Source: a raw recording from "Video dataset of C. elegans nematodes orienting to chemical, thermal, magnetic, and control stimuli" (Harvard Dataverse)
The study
The authors filmed groups of wild-type C. elegans in chemical, thermal or magnetic gradients and in matched controls, to compare behavioural strategies during migration. This is one of many recordings, one movie per assay, collected for tracking worm centroids.

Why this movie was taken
It is one thermal-gradient assay. Nominally 20-30 day-1 adult N2 worms, raised at 25 C, were placed in a droplet at the centre of a 10 cm square of agar, at about 23 C in a 0.5 C/cm gradient (20 to 25 C edge to edge) present throughout. Gradient direction in the image is unknown. Worms can leave only once the droplet is absorbed, at an unrecorded time. Unlabelled greyscale USB-microscope view: worms are small bright curves. 360 frames, 5 s apart, about 30 min (inferred; no clock). Roughly 56 um/pixel (inferred), central ~36 mm only, so worms may leave or re-enter. Clumped worms merge and undulations are not resolved. Background subtraction dims static objects, including worms that stay put for nearly the whole movie, and leaves dark halos around clumps. Fixed marks are taken to be plate features, reflections or pen marks of unknown meaning.

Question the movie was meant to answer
How do worms move and distribute over time from a central start in a linear thermal gradient, and is there any directional bias?

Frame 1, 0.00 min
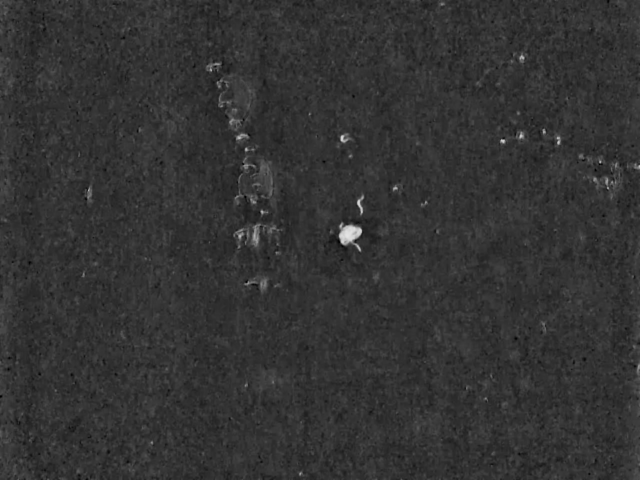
The system is a group of day-1 adult *C. elegans*, each about a millimetre long, crawling by passing dorsoventral bends of the body-wall muscle along its length against wet agar. From other work, the paired AFD neurons in the head sense warming and cooling through cGMP signalling, with sensitivity tuned by the temperature the worm has recently lived at. AFD acts through interneurons such as AIY to alter turning and steering. These worms grew at 25 C and start near 23 C, so a remembered preference would favour the warm side. However, warm-seeking is often weaker than cold-seeking, and in one study worms below their cultivation temperature showed no bias at all (PMC1450292). A worm crossing this whole view would meet less than 2 C of change. The test is whether dispersal is biased or resembles an undirected search.

At present dispersal has barely begun. Most of the worms are probably packed in the central clump, which is only slightly wider than one worm is long, so they cannot be counted. Two worms are already free: one lies just beyond the clump in an S-shaped crawling posture, and another, tightly curled, lies about 5 mm out on the same side. At least one more body projects from the clump's edge. Surface tension has therefore probably released some worms already, while mutual contact and residual liquid may hold the rest. Two escapees give no evidence of a shared direction.

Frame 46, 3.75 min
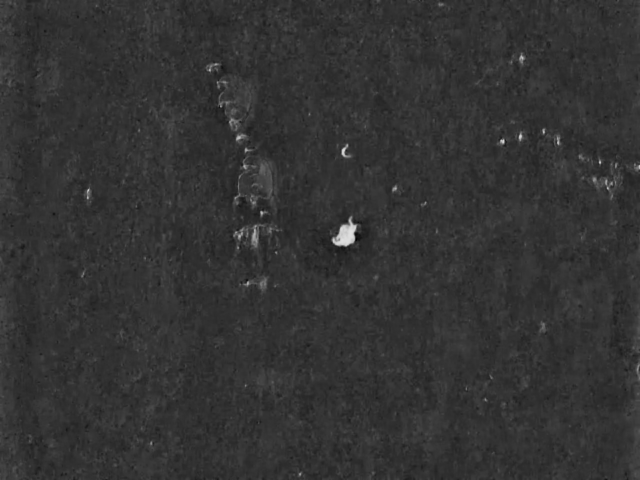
Dispersal is stalled: the worms in the clump are active but held, while free worms search locally without making lasting progress outward. Different bodies protrude from the clump as its outline keeps changing, so the worms are generating bending force. Leftover liquid probably still pulls them together more strongly than they can push against the agar.

Both escapees turn back. The nearer one crawls outward at about 100 µm/s, reaches the farther one by 0.50 min about 4-5 mm out, and touches it. They part at once, and one of the two curves back and merges with the clump at about 1.2 min. That return is a choice of path rather than a pull, because it crawls most of the way well clear of the mass. The remaining worm moves outward, comes back toward the clump, pauses, then heads out again, staying roughly 3.5-6 mm away. Its strong bends fit repeated turning. In other studies, worms recently taken off food search this way, reversing and turning often through command circuits including AVA and AIB. Its shuttling of about 2.5 mm spans at most about 0.12 C, and shows no sustained thermal bias.

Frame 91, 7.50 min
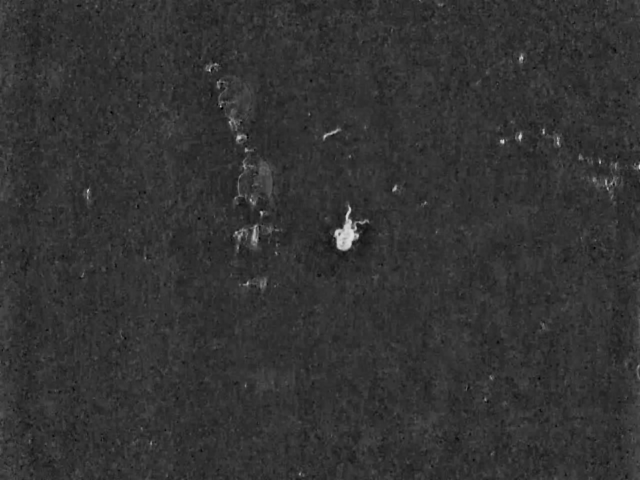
The clump is loosening, but worms that break away still do not disperse. More bodies now reach outward, and by 7.50 min two extend most of a body length, the upper one with a crawling wave along it. They are therefore probably gripping agar as the liquid film thins and its capillary hold weakens. The other, a thin hooked body, has kept almost the same place since about 5.6 min, so that worm is barely moving.

Release is brief when it comes. One worm curls tightly just clear of the upper side at 5.6-5.8 min and is back in contact by 5.84 min. Another gets clear below at about 5.84 min, coils, and crawls to nearly 3 mm out by 6.42 min. It then turns around and visibly crawls back, merging with the clump by about 7.0 min. It was crawling freely when it turned, so chance reversal or attraction to neighbours explains its return better than a film drawing it back.

The original free worm curls tightly at 4.33 and 6.25 min and straightens between, consistent with omega-like turns, although the reversals that usually precede these are unresolved. From 5.00 min it stays within about one body length, near 6 mm from the clump, so steep turning is cancelling its travel. It spans only a few hundredths of a degree, again showing no thermal bias.

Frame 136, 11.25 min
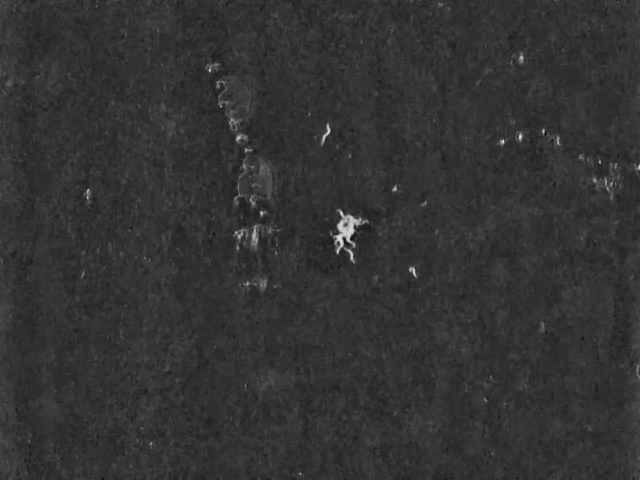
The clump is changing from a packed mass into a loose tangle of separately crawling worms, and one worm now gets away. Shifting gaps open between bodies from about 8.75 min, and by 11.25 min several bent bodies reach out on different sides. The liquid bridging them is therefore probably draining into the agar, leaving each worm freer to bend. Mutual attraction is a weaker explanation for the earlier hold, because the N2 form of the neuropeptide receptor NPR-1 suppresses aggregation in other work.

The escapee is clear by 10.67 min and makes a real run, about 3.3 mm in 25 s (roughly 130 µm/s), to nearly 5 mm from the clump at 11.00 min. Then it backs or turns and is at about 4 mm by 11.25 min, so even the first good run is partly undone. It leaves on a broadly opposite side from the original free worm. That worm barely shifts until 8.75 min, wanders about a body length, curls tightly at 10.00 min, then straightens on a steeply different heading, consistent with another omega-like turn and continued local search. Two worms on opposing sides show no shared thermal bias, and the escapee's trip spans at most about 0.25 C.

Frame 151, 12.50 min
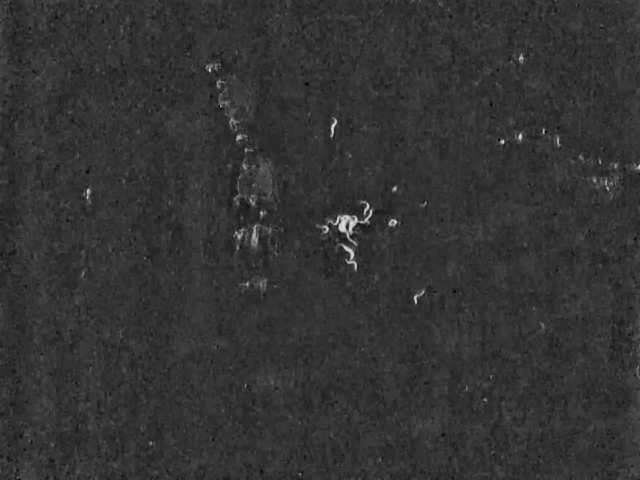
The clump is breaking up into individually crawling worms, but release still leads to local search rather than outward travel. By 12.33 min two more worms are clear, and by 12.50 min others stretch away on several sides while the packed core has shrunk. Release in many directions fits the holding film failing all around the group, probably as the last liquid soaks in, better than worms responding to a thermal cue.

Among the new leavers, one reaches about 2.5 mm and coils into a ring at 12.50 min, probably a deep omega turn. The other is back beside the clump. The earlier escapee moves out to roughly 7.5 mm by 12.08 min, covering over 2 mm in 15 s (about 160 µm/s), so free worms can crawl briskly here. It then doubles back to about 5.5 mm. Its changes in heading, not slow crawling, limit its displacement. The original free worm keeps bending but shifts less than a body length. None of this shows a thermal bias yet.

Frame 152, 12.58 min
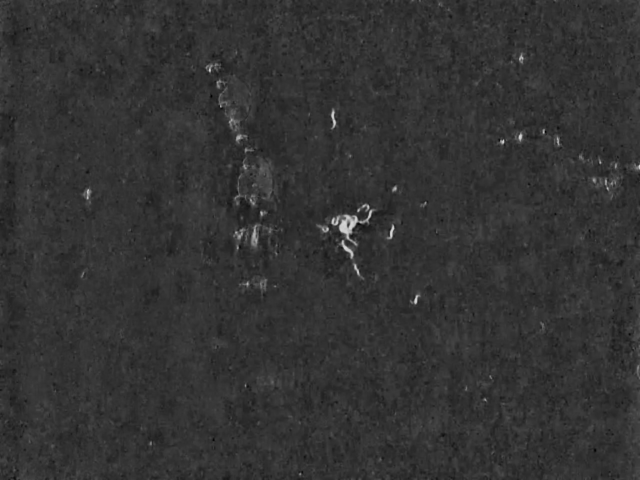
Over these five seconds the system is mostly turning and loosening, with at least one worm peeling away from the group. The worm coiled about 2.5 mm out has opened into a nearly straight body with one hooked end, and lies about half a millimetre from its earlier centre. Such quick recovery supports an omega turn, in which deep ventral bending swings the head toward the tail before forward crawling resumes. Its new heading is uncertain because head and tail cannot be told apart.

Beside the clump, the outermost worm on one side extends and moves about 0.5 mm farther out (roughly 110 µm/s), opening a gap from its neighbour, so liquid no longer holds it strongly. Others bend more deeply, including one that tightens into a loop, probably reorienting or still partly tethered. The original free worm shifts outward by about 0.5 mm, while the earlier escapee mainly changes posture. These steps span only hundredths of a degree and reveal no thermal bias.

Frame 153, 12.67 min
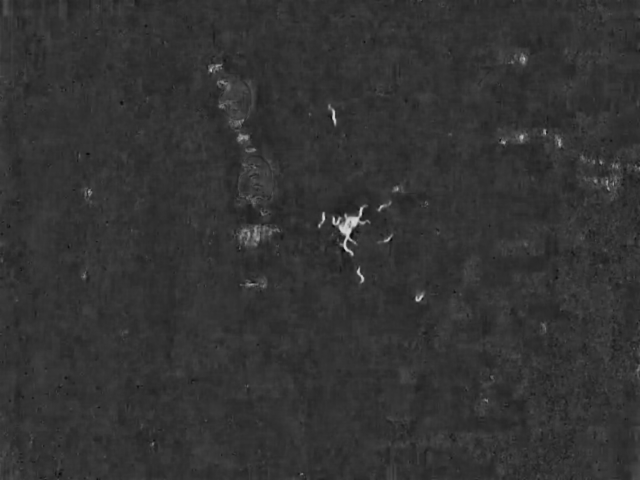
Release continues, and it is now fast enough to see within five seconds: at least six worms lie clear of the core. On one side of the clump, two worms had been bent beside each other. One is now free and stretched about 1 mm farther out (roughly 200 µm/s), probably the S-shaped one, whose outer end already pointed that way. The other still contacts the core. So a worm that breaks away can push at near full crawling pace, and liquid no longer limits it much. On the opposite side, a looped worm has straightened and shifted about 0.5 mm, so its deep bend was a turn rather than lasting tethering.

Release is still reversible, since the worm between the core and the lowest leaver now touches the core again. The worm that uncoiled earlier has turned steeply and moved about 0.5 mm. The earlier escapee, about 5 mm out, has folded tightly, probably into another omega turn, while the original free worm stays extended and edges outward. Leavers on opposite sides and steps spanning at most about 0.05 C fit undirected search.

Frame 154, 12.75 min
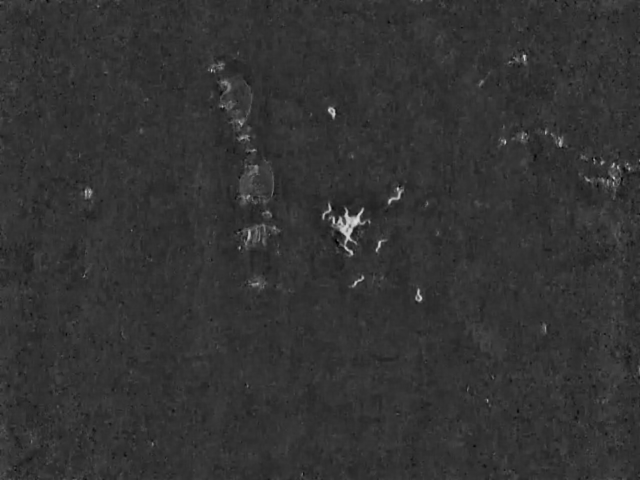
Release pauses while turning dominates: no new worm has clearly left, but several free worms change course sharply. The original free worm, nearly 7 mm out, closes from a nearly straight body into a ring within five seconds. The earlier escapee, about 5 mm out on the other side, tightens its fold into a loop with one straight end, still in place. Both postures fit omega turns, in which head and neck motor circuits drive a deep ventral bend. One ends an outward run and the other prolongs a pause, so pivoting again costs outward travel. Two leavers 2-3 mm out swing to steeply different orientations while shifting about half a millimetre or less.

The leaver on the upper side instead continues its run, gaining about 0.8 mm (roughly 150 µm/s). Within the clump, bodies bend apart and gaps widen, so the hold is probably still weakening, though the worms stay in contact. One run spanning at most about 0.05 C among mixed turns shows no thermal bias.

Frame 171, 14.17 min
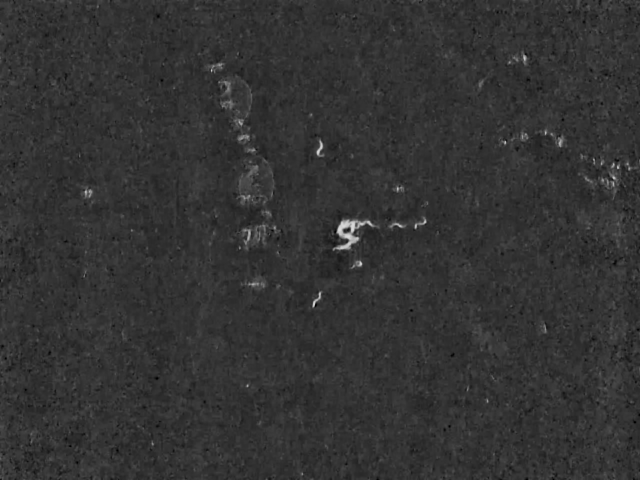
The group is still reshuffling rather than dispersing: worms leave, crawl briskly, then curve back or rejoin. Worms clear of the clump rise from about six to seven by 13.67 min, then fall to about five as one re-enters from the lower side. The original free worm opens its ring, turns again nearly 7 mm out, then runs about 2 mm back toward the group by 13.92 min (roughly 105 µm/s) before pausing. The earlier escapee also opens its loop, and between 13.10 and 13.60 min it makes the longest run so far, about 5 mm in 30 s (roughly 165 µm/s). That run curves around the lower side of the clump, so it ends closer in, at about 3.5 mm. A third worm reaches nearly 5 mm on the upper side, then doubles back.

At these speeds free worms could be much farther out, yet all lie within about 5 mm, because curved and reversed paths cancel their travel. This fits local search. The remaining bodies draw into a compact tangle, so breakup is not steady; residual moisture or contact may recapture returning worms. Two free worms line up beyond a third still touching the clump, probably by chance. Free worms on several sides show no thermal bias.

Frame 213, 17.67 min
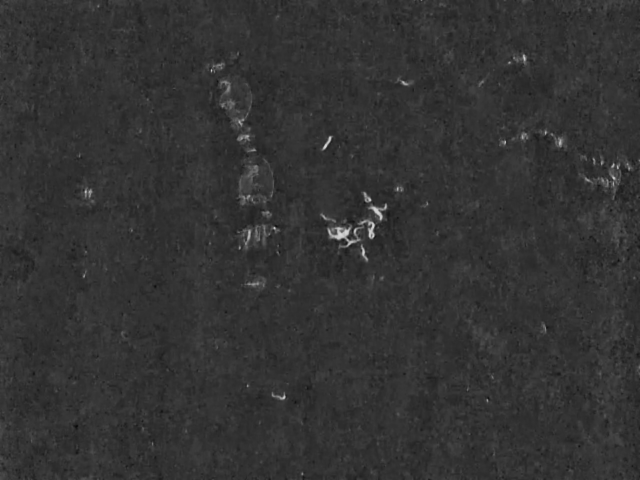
Dispersal now begins to outweigh local search, but only in a few worms. The free worm on the lower side stays mostly about 4-6 mm out and curls into a ring at 15.34 min, probably an omega turn. After 17.09 min it runs nearly 4 mm in 35 s (roughly 110 µm/s), ending about 10 mm out. Another worm, probably one that left the clump after 15.92 min, is about 8 mm out by 16.50 min, swings widely by 17.09 min, then almost stops near 9 mm. In other work, turning falls and runs lengthen after prolonged time off food; two worms only hint at that, and a third keeps bending in place near 5 mm.

The compact tangle divides into a core and a linked side group, then opens by 17.67 min into distinct bodies, so liquid and contact probably hold them less. One outlying worm curves back and probably rejoins. The two farthest worms lie in nearly opposite directions, so they show no shared thermal bias, though up to about 0.9 C could separate them.

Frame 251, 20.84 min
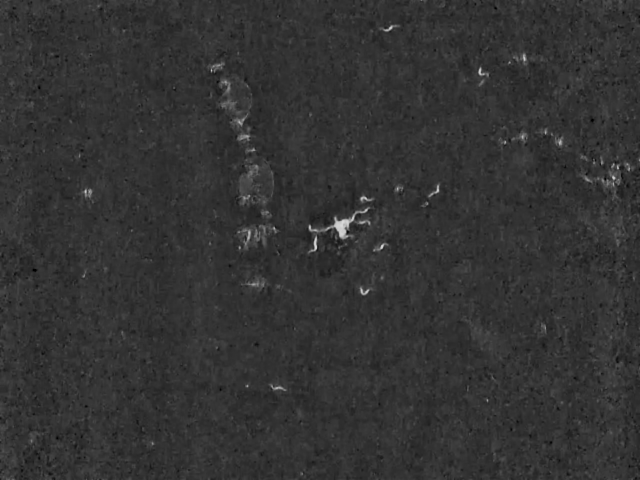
Worms are now travelling farther, but long runs still end in turns, so exploration widens without becoming directed migration. The worm that had been bending about 5 mm out runs roughly 6.5 mm outward between 18.17 and 19.25 min (about 100 µm/s). The slowed worm near 9 mm turns, then covers about 4.5 mm in 30 s on a similar course. These runs fit falling turn rates with time off food. Both worms then curve back near the limit of view, which is not a plate boundary, although one may briefly have left. The worm on the opposite side wanders within about 3 mm without gaining distance.

Near the start, the tangle packs into two masses by 19.75 min, so the earlier loosening was not lasting. The side group then comes apart, and free worms appear on several sides, one about 5.5 mm out by 20.84 min. A dense core persists, probably still bound by contact and moisture. Two worms sharing an outward course could hint at bias, but their return argues against a sustained one.

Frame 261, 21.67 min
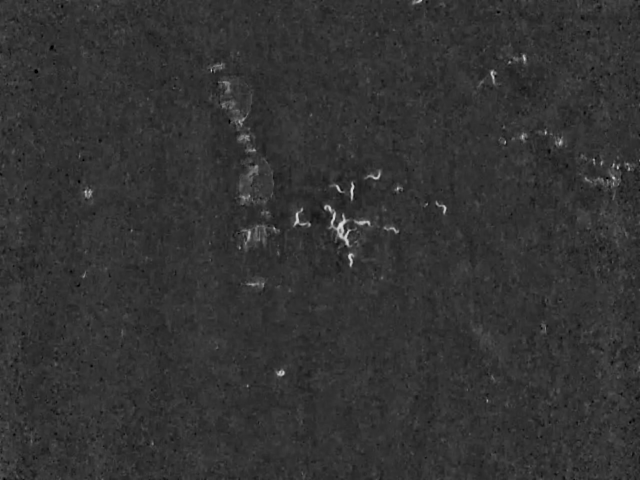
The starting group is now coming apart faster, and released worms search nearby on nearly every side. The dense core opens within about half a minute into a branched tangle with gaps, so few bodies are still packed tightly. About eight worms lie clear of the core near the start, against four to six before, including two that come free on the upper side after 21.50 min. This fits a failing capillary hold, though earlier loosening reversed.

The free worms still turn heavily. Two on the left curve until they touch. A worm below crawls back to the core; a body there, probably the same one, holds a ring from 21.42 to 21.60 min, then uncoils, consistent with an omega turn.

Farther out, the lower outlier moves inward by about 1.5 mm, then turns and curls into a ring. The uppermost advances, backs up slightly and reaches the view's edge about 13 mm out, so its earlier return was temporary. A third outlier, about 12 mm out on the upper right among the fixed marks, bends but shifts less than a millimetre. Outliers on such different sides, only one of them gaining ground, argue against a shared thermal bias.

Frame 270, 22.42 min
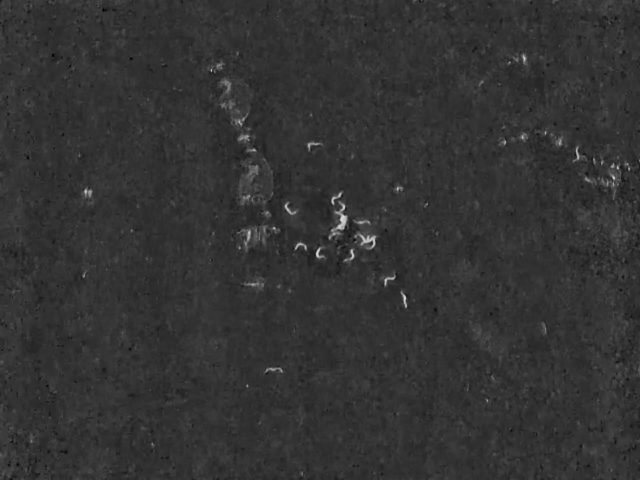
Dispersal is now clearly mixed: a few worms hold long runs while most still turn close to the start. The outlier on the upper right, which had been bending almost in place about 12 mm out, crawls roughly 6 mm in 45 s (about 140 µm/s) but mostly sideways, ending near 13.5 mm, so its run gains little distance from the start. The uppermost worm disappears at the edge of view, so it probably left.

The core opens, then draws into a smaller dense mass by 22.34 min as a second knot forms beside it, probably through contact and residual moisture. About eight single worms surround them. The touching pair on the left separates. Many are sharply curved, fitting continued reorientation. Two line up end to end by 22.34 min, then part about 4-5 mm out, while another reaches about 5 mm on the upper side. The lower outlier uncoils but barely travels, consistent with an omega turn followed by local bending. These varied courses show no shared thermal bias.

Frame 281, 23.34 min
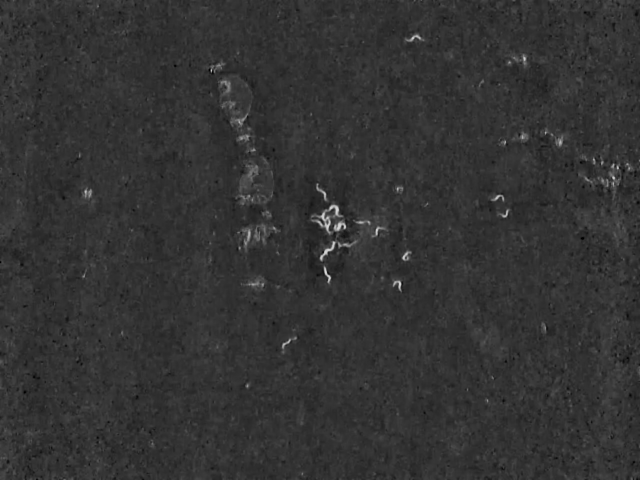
Run-and-turn search now brings worms back inward as readily as it sends them out. A worm leaves the core's right side and runs about 7 mm outward in 45 s (roughly 155 µm/s), while the far upper-right worm comes inward from about 13.5 to 9 mm. They end about a millimetre apart, both curved, so their paths are converging, probably by chance. Opposite courses along a similar line argue against a shared thermal bias there.

Another worm enters at the top edge after 22.75 min, possibly the one that left. The lower outlier curls at 22.84 min, then moves inward by about 1.5 mm, consistent with a reorienting turn. Several nearer worms also return, leaving the left side nearly empty.

The core stays dense until 23.00 min, then loosens into bent, separable bodies still touching, so residual liquid probably holds them weakly. One thin body just right of the core keeps the same shape and place while its neighbours rearrange. It is a worm rather than a plate mark, because that spot was bare agar at the start and a hooked body grew out of the clump there at about 5-6 min. It is therefore alive but inactive, injured or dead; the movie cannot say which.

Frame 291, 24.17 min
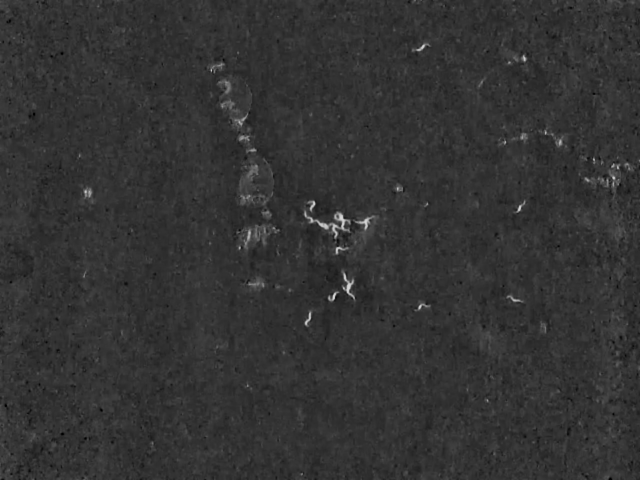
The packed core has given way to a loose chain of separately bending worms, while the free worms still cancel much of their travel by turning. By 23.75-23.92 min gaps separate most bodies, and they later touch mainly end to end, so residual liquid is probably holding them much less. Three worms also gather about 4 mm below the start, at least one having crawled back inward. Chance collisions can therefore renew contact away from the original clump.

The far pair touches at 23.50 min, then parts. One stays within about 1 mm, while the other runs 5 mm in 25 s (about 200 µm/s) before heading back inward. The uppermost worm runs about 2 mm, compacts, then returns almost to its starting place, consistent with a reversal or omega turn. The thin body beside the core stays put as another worm reaches it.

Most distant worms now lie on the right, a possible bias, but there are few and their courses are mixed.

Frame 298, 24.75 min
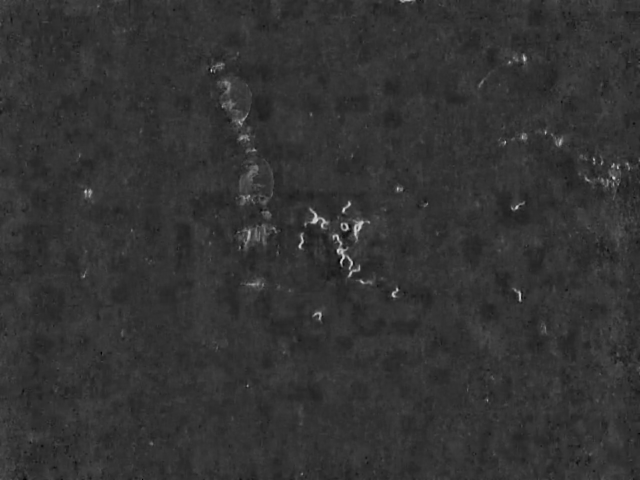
The old core no longer behaves as one mass: its chain breaks into small groups and single worms, although contact still links many of them. By 24.50 min a left group, a right group and a few worms below stand apart, and one worm lies free above. Another peels off the left group by 24.67-24.75 min, so the remaining liquid probably joins only bodies that touch. The trio below shifts upward and meets worms descending from the core, making a new chain, which shows that inward crawling renews contact.

One worm in the gap holds a ring from about 24.50 to 24.75 min, longer than a typical omega turn, perhaps through prolonged or repeated bending.

The uppermost worm runs over 2 mm outward, then skirts the edge of view about 13 mm out. The two far-right worms repeatedly bend or compact but shift only about 1 mm, while a nearer one coils, then returns inward by about 1.5 mm. Their lack of outward progress weakens the possible rightward bias.

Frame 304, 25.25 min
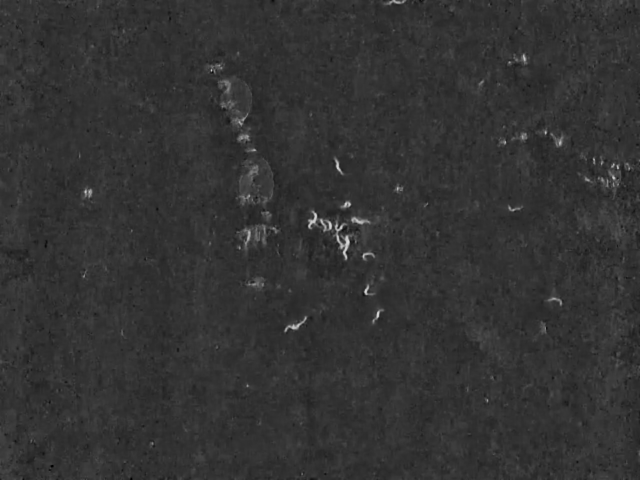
The starting group continues to come apart into worms that crawl in different directions, and contacts now separate as quickly as they form. The chain below the start shortens as some bodies draw back up toward the core. Its lowest worm comes free by 24.84 min, but this worm and the next one above it then mostly bend in place, so little liquid remains to hold them and turning limits their travel. The ring in the core also opens by 24.84 min.

Two worms touch above the core at 24.92 min. One then runs upward about 2.2 mm in 20 s (roughly 110 µm/s), while the other stays coiled. A worm from the left side crawls about 4 mm downward in 25 s and meets another worm end to end.

Two free worms on the right coil and then move off, consistent with omega turns: the nearer heads downward by about 1.5 mm, the farther about 2 mm outward. The other far-right worm turns without net gain. Departures upward, downward and to the right still show no shared thermal bias.

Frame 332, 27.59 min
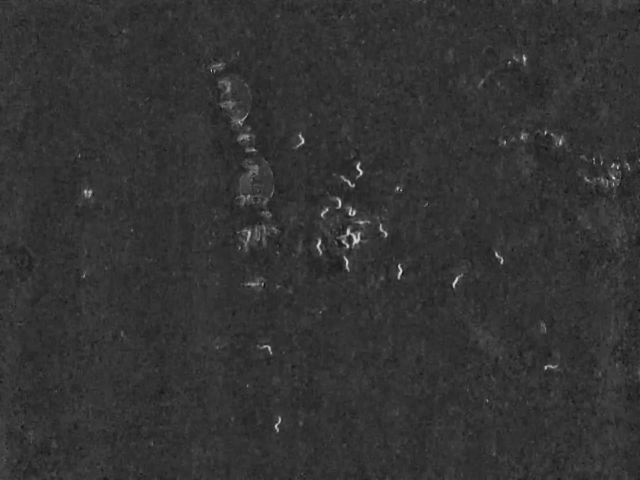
The clump finally resolves into mostly separate crawlers, although turning still keeps about ten of them within 6 mm of the start. The chained groups keep re-forming until about 26.84 min, then open, and by 27.59 min only a knot of roughly four or five bodies remains. Liquid therefore probably holds few worms now. With about five farther out, roughly 20 are visible, near the nominal group size. The thin worm beside the core still has not moved although its neighbours have crawled away, so liquid is not what keeps it there; it is inactive.

The lower-left pair parts, draws close again by 27.17 min, then one runs about 4 mm farther downward in 25 s (roughly 160 µm/s). One far-right worm turns almost in place between 26.00 and 26.84 min, probably pivoting, then crawls about 4 mm down and inward. Its neighbour roams in loops about 10-14 mm out. The uppermost worm leaves view.

Distant worms now lie to the right and below, with few on the left. That asymmetry is suggestive, but mixed headings and unseen leavers keep it from establishing thermal bias.

